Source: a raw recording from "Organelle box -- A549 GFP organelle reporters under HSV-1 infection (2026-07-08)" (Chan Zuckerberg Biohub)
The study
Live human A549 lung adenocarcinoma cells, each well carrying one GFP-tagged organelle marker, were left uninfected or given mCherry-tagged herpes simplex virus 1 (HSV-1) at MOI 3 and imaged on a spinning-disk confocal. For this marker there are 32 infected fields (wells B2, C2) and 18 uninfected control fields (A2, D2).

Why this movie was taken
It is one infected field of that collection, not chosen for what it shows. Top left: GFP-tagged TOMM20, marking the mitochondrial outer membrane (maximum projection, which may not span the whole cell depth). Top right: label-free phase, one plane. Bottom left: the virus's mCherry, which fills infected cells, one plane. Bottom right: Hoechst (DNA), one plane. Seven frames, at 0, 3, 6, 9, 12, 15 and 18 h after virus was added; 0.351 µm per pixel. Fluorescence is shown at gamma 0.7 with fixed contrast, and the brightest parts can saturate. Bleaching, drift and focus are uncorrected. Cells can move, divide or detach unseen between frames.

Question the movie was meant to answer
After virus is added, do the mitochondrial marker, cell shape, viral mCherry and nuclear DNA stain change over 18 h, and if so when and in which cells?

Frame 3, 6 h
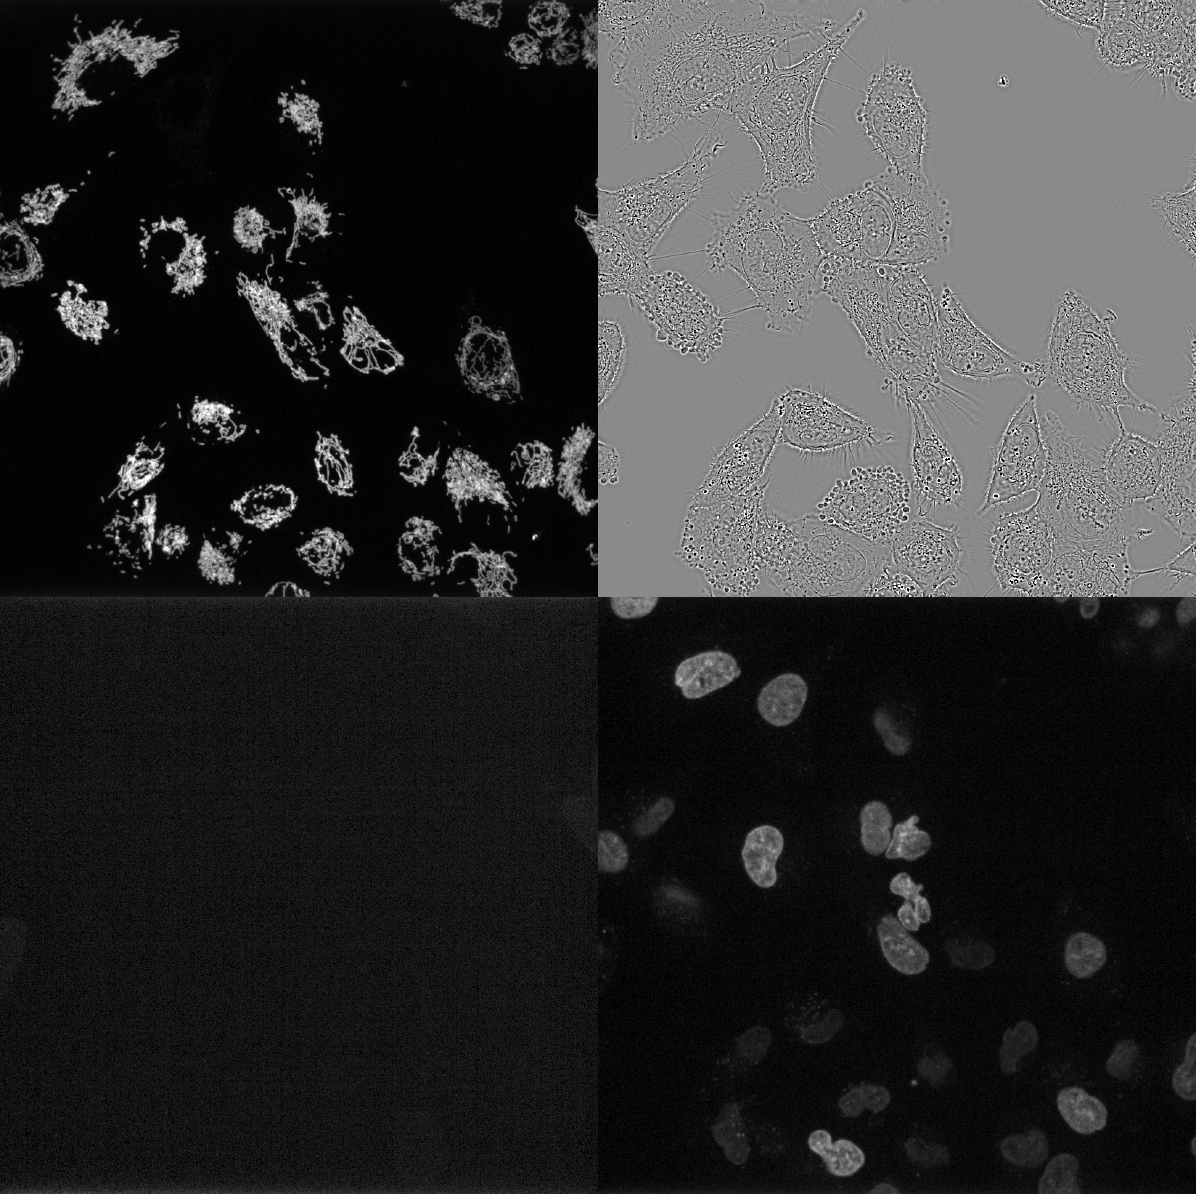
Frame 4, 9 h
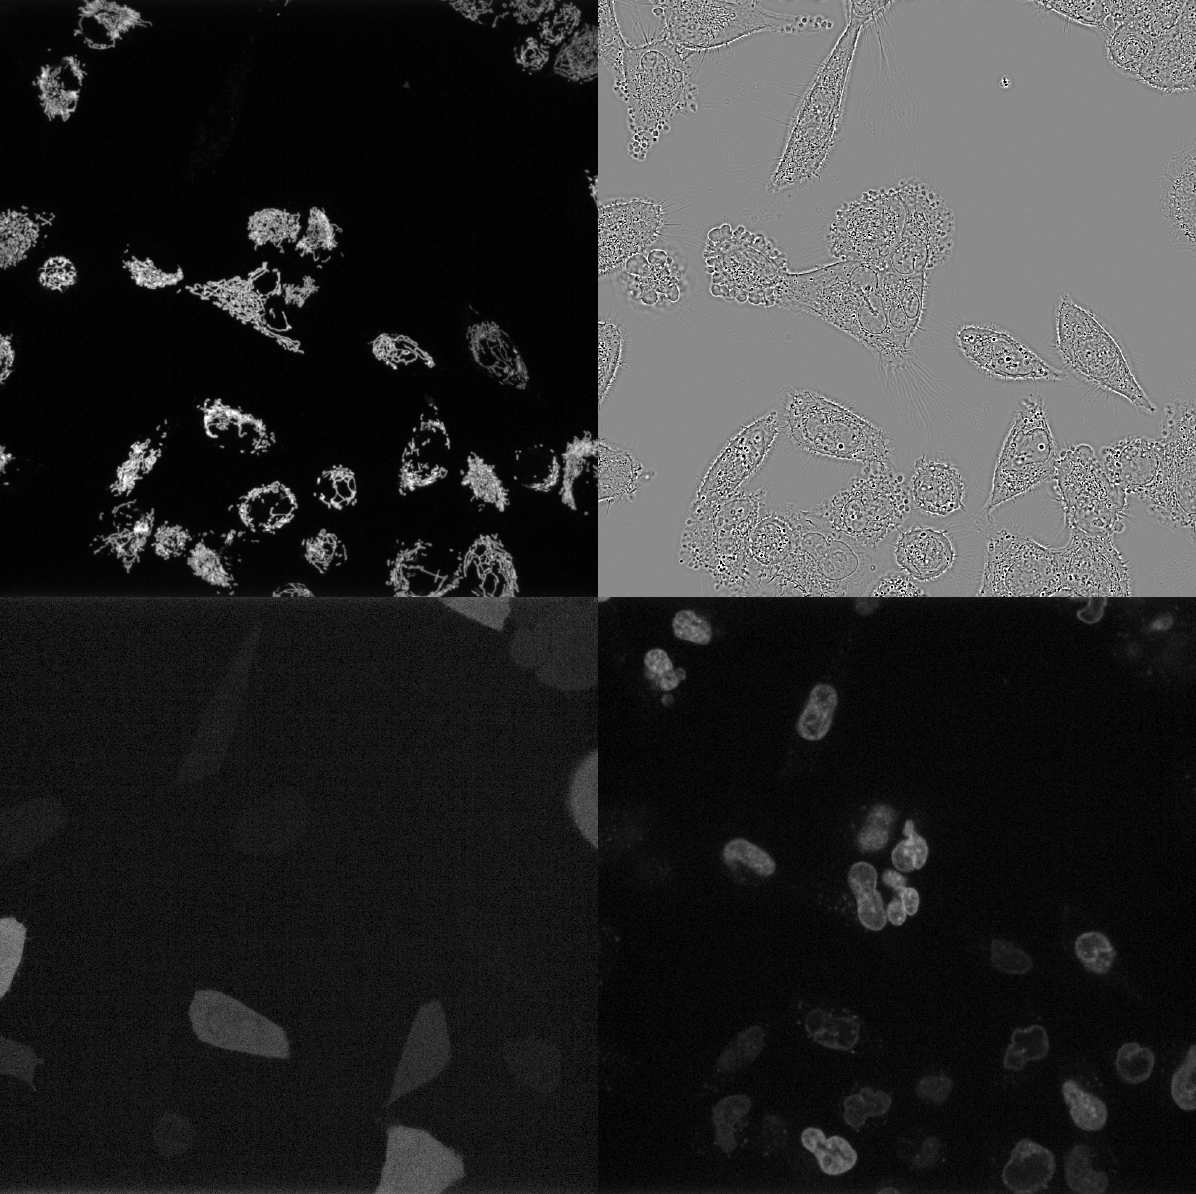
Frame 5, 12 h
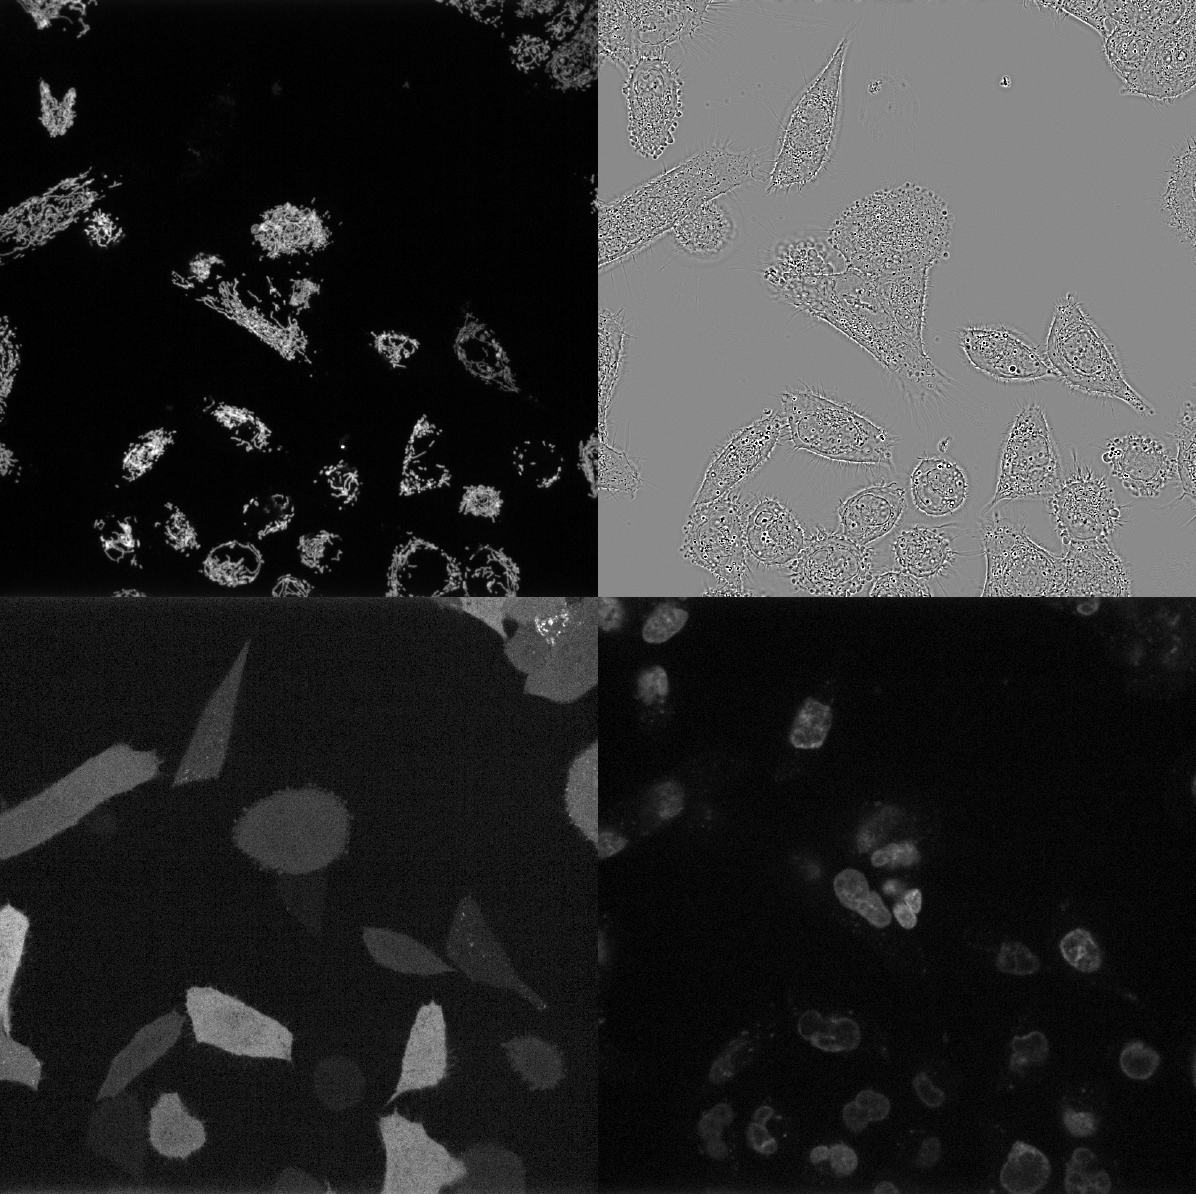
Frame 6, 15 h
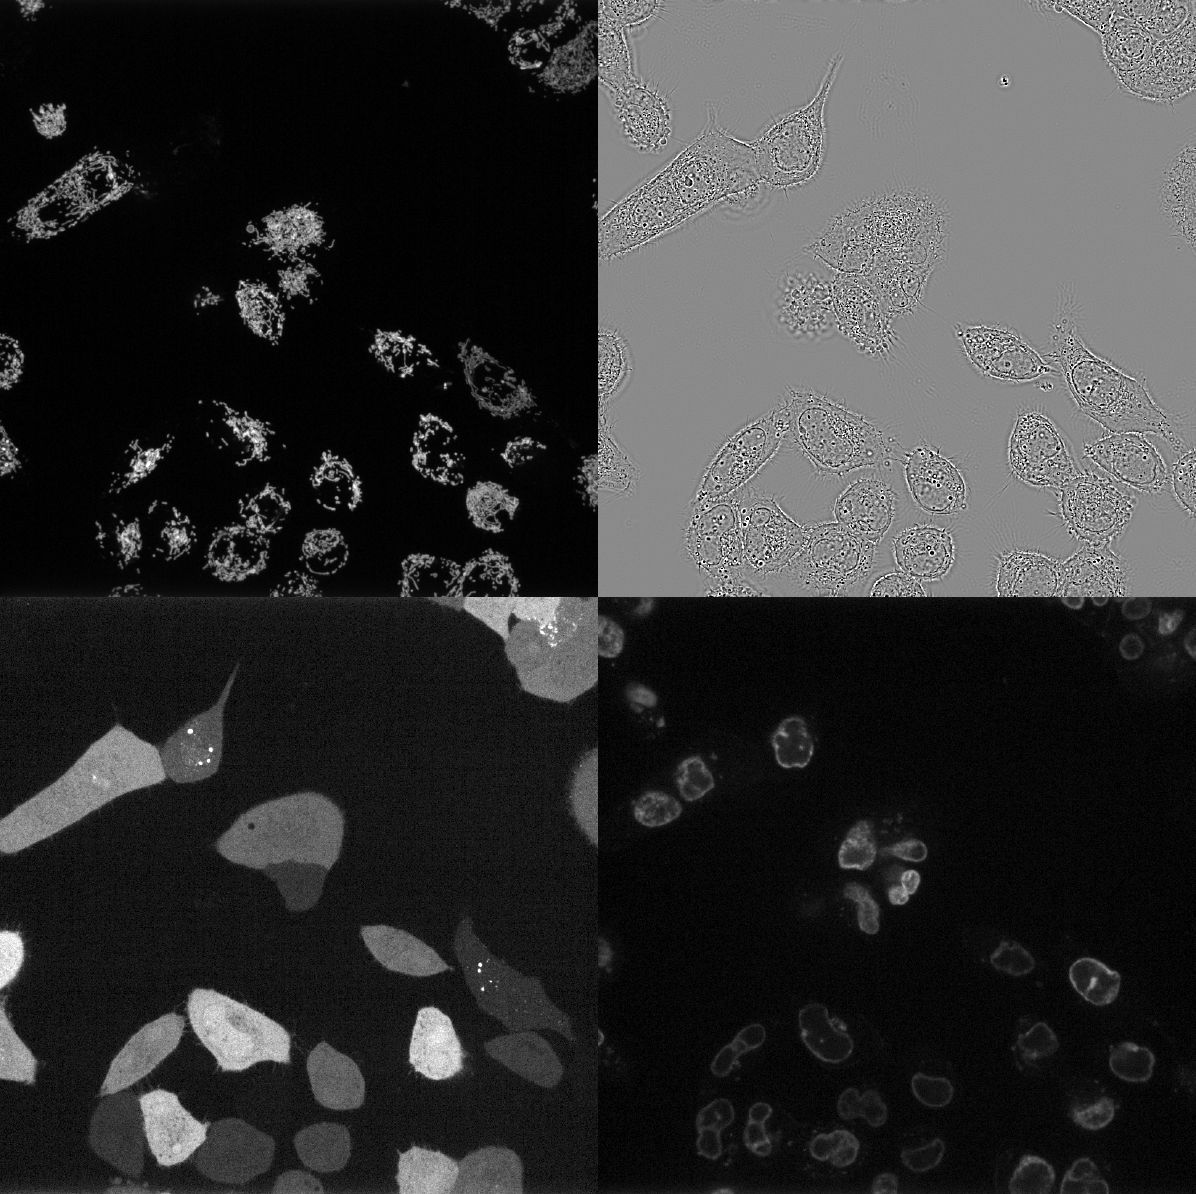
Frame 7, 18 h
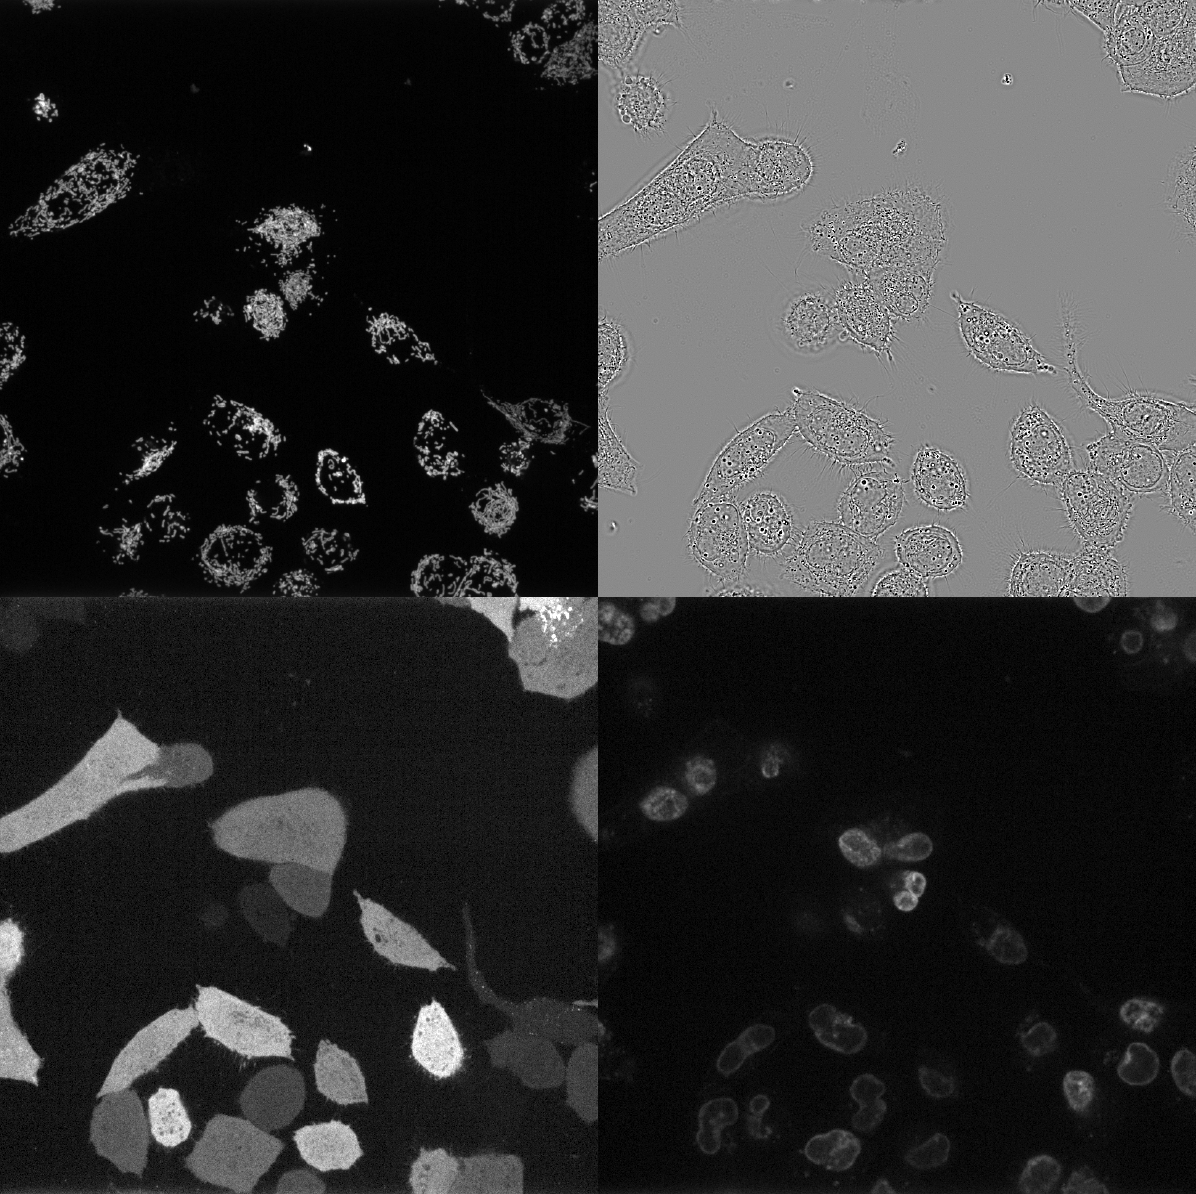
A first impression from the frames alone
Two infected neighbours probably fuse between 9 and 12 h while an adjacent sister cell stays separate. Seen: at 9 h faint mCherry fills one cell and stops at its border with the neighbour. From 12 h one smooth body has level mCherry, the two mitochondrial masses are one, and two nuclei are visible inside it at 15 h. The other daughter touches this body but keeps a sharp reporter step through 15 h, so contact or blur alone does not level the signal. Known: HSV-1 glycoproteins can fuse cells, and syncytium formation depends on viral strain and cell type. Inference: the cells fused and mixed cytosol and mitochondria, selectively with one neighbour. Overlap, or reporter onset in the second cell at a matching level, could look the same at 3 h sampling.

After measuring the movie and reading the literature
Two herpes-infected lung cells probably merge into one
Between 9 and 12 hours after herpes virus was added, two neighbouring cells, only one of them clearly making the viral red marker, became what looks like a single two-nucleus cell with even red marker, while a touching third cell stayed distinct; a similar change was seen in one clear and one likely pair in another well.

Herpes simplex virus carries membrane-fusing proteins and, depending on strain and cell type, can make infected cells join. This movie shows one pair that very probably did so. Membrane merger itself was not tested: there is no z-stack, membrane label, fast imaging or glycoprotein block.

Seen: at 9 h two neighbours touch. The left is faintly mCherry positive (7.4 units), the right nearly blank (1.0), and the signal ends at a curved phase border. By eye the right cell is one daughter of the 0 h division and the left cell is not the other. At 12 h mCherry is 95 on the left and 98 on the right with no step between, over 937 µm2 instead of 449. At 15 and 18 h two nuclei lie inside the body; a 9% gradient appears at 18 h.

The touching lower cell, the true sister, keeps its step: 14, 74 and 146 against about 96, 228 and 265. Contact and blur therefore do not level the signal. The ratio rises from 0.15 to 0.55, from its own expression or a narrow leak, so 1 of 2 touching partners merged by 18 h and selectivity could be delay.

The phase border disappears and the mitochondrial masses become continuous, but these are weaker than the reporter. The certain border with the lower cell is also hard to trace in phase at 12 h, and the GFP projection can make overlapping masses look joined. Mitochondrial mixing is not shown. The projection cannot produce the level mCherry, which is a single plane, though overlap outside that plane is not excluded.

In well C2, one clear pair goes from 46 against 0.3 at 9 h to one stepless body with two nuclei at 12 h; it is 10-20% uneven (222 against 251, later 558 against 671). A field-edge pair goes from 7.5 against 1.2 to 70 against 66, with one dim tip at 15 h. C_2_1 gives a weak candidate with a 20% mismatch. B_2_0 gives touching cells that stay distinct. Two uninfected movies showed none by eye but lack the reporter.

Independent reporter onset at a matching level is the main rival: touching pairs matched within 5% in 1 of 20, 3 of 31 and 2 of 34. I put fusion of this pair at about 87%. A viral cause is untested and the strain unstated.

The record has no paper and mentions no fusion. The nearest paper opened, PMC5962101, already describes HSV-1 syncytia and partner preference in Vero cells. What remains is a live pairwise example in A549, and a practical warning: such bodies would confuse single-cell tracking after about 9 h.

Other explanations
1. The second cell starts its own reporter at a matching level, membrane intact: about 6%. Against: 3% match at 12 h and no step at 12, 15 or 18 h. Touching nuclear pairs within 5% were 1 of 20, 3 of 31 and 2 of 34 at 12, 15, 18 h, counts that include this body and probably other same-cell pairs. Fast imaging would decide; not available.
2. One cell lies over or under the other, hidden by the single mCherry plane and the GFP projection: about 5%. Against: both nuclei are in the Hoechst plane at 15 and 18 h inside the level mCherry, and no step or dip shows. A z-stack would decide; not available.
3. Reopened or unfinished division bridge: about 1%. By eye the pair are not the two daughters of the 0 h division; an older sibling relation cannot be checked.
4. Pre-existing binucleate cell: about 1%, as two bordered cells are seen at 6 and 9 h. Binucleate or giant cells do pre-exist elsewhere (C_2_1 at 3 h; uninfected D_2_7).
5. Saturation, gamma or repeated/spliced frames: not supported (neighbours in the same frames keep their steps).
6. Partner selectivity versus mere delay: cannot tell. 1 of 2 touching partners followed here merged; the other's rising ratio (0.15, 0.33, 0.55) fits its own expression or a narrow leak.

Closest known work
Nearest: PMC5962101 (opened at passages), HSV-1 fusion and PTP1B. Same: HSV-1-infected cells fuse at about 12-18 h; with salubrinal or gK syncytial mutants infected cells prefer infected partners, with gB syncytial mutants adjacent uninfected ones. Differs: the passages read describe Vero cells, fixed counts, syncytia of 3 or more nuclei, and a drug or mutant. Left as new: a live before-and-after record of pairwise merging in A549 cells, 1 pair here plus 1 clear and 1 likely in another well.
- PMC10675736 (opened at passages): strain- and US7-dependent HSV-1 syncytia. A549 is among the lines kept; the passages read show no live two-cell sequence.
- PMC12499918 (opened at passages): syncytial HSV-1 variants arising on passage in Vero cells. Plaque-level study.
- PMC13556964 (review, opened at passages): gB and gK/UL20 determinants of syncytia. No movie in the passages read.
- PMC7948757 (opened at passages): reporter HSV-1 with TOM20 in fixed fibroblasts. No fusion in the passages read.
- PMC6249643 (opened at passages): live holo-tomography of HSV; the passage read lists syncytia only as a general effect.
- PMC10892784 (abstract only): strain ANG gB and enhanced cell-cell fusion.

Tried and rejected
- Two B_2_0 groups that looked merged in a log-scaled overlay kept sharp mCherry steps to 18 h: not fusion.
- The large binucleate C_2_1 cell was already binucleate at 3 h.
- The main movie's left-edge binucleate body is cut by the field edge: possible, not counted.
- C_2_1 upper left: separate mitochondria at 9 h, shared body at 15 h, but a 20% mismatch and a third cell overlapping: weak candidate only.
- Automated nuclear pairing as a fusion rate: rejected, since same-cell lobes and defocused nuclei contaminate it and it missed the main pair at 12 and 18 h. Used only as a rough guide to chance matching.
- Label conservation: rejected because new mCherry synthesis dominates.

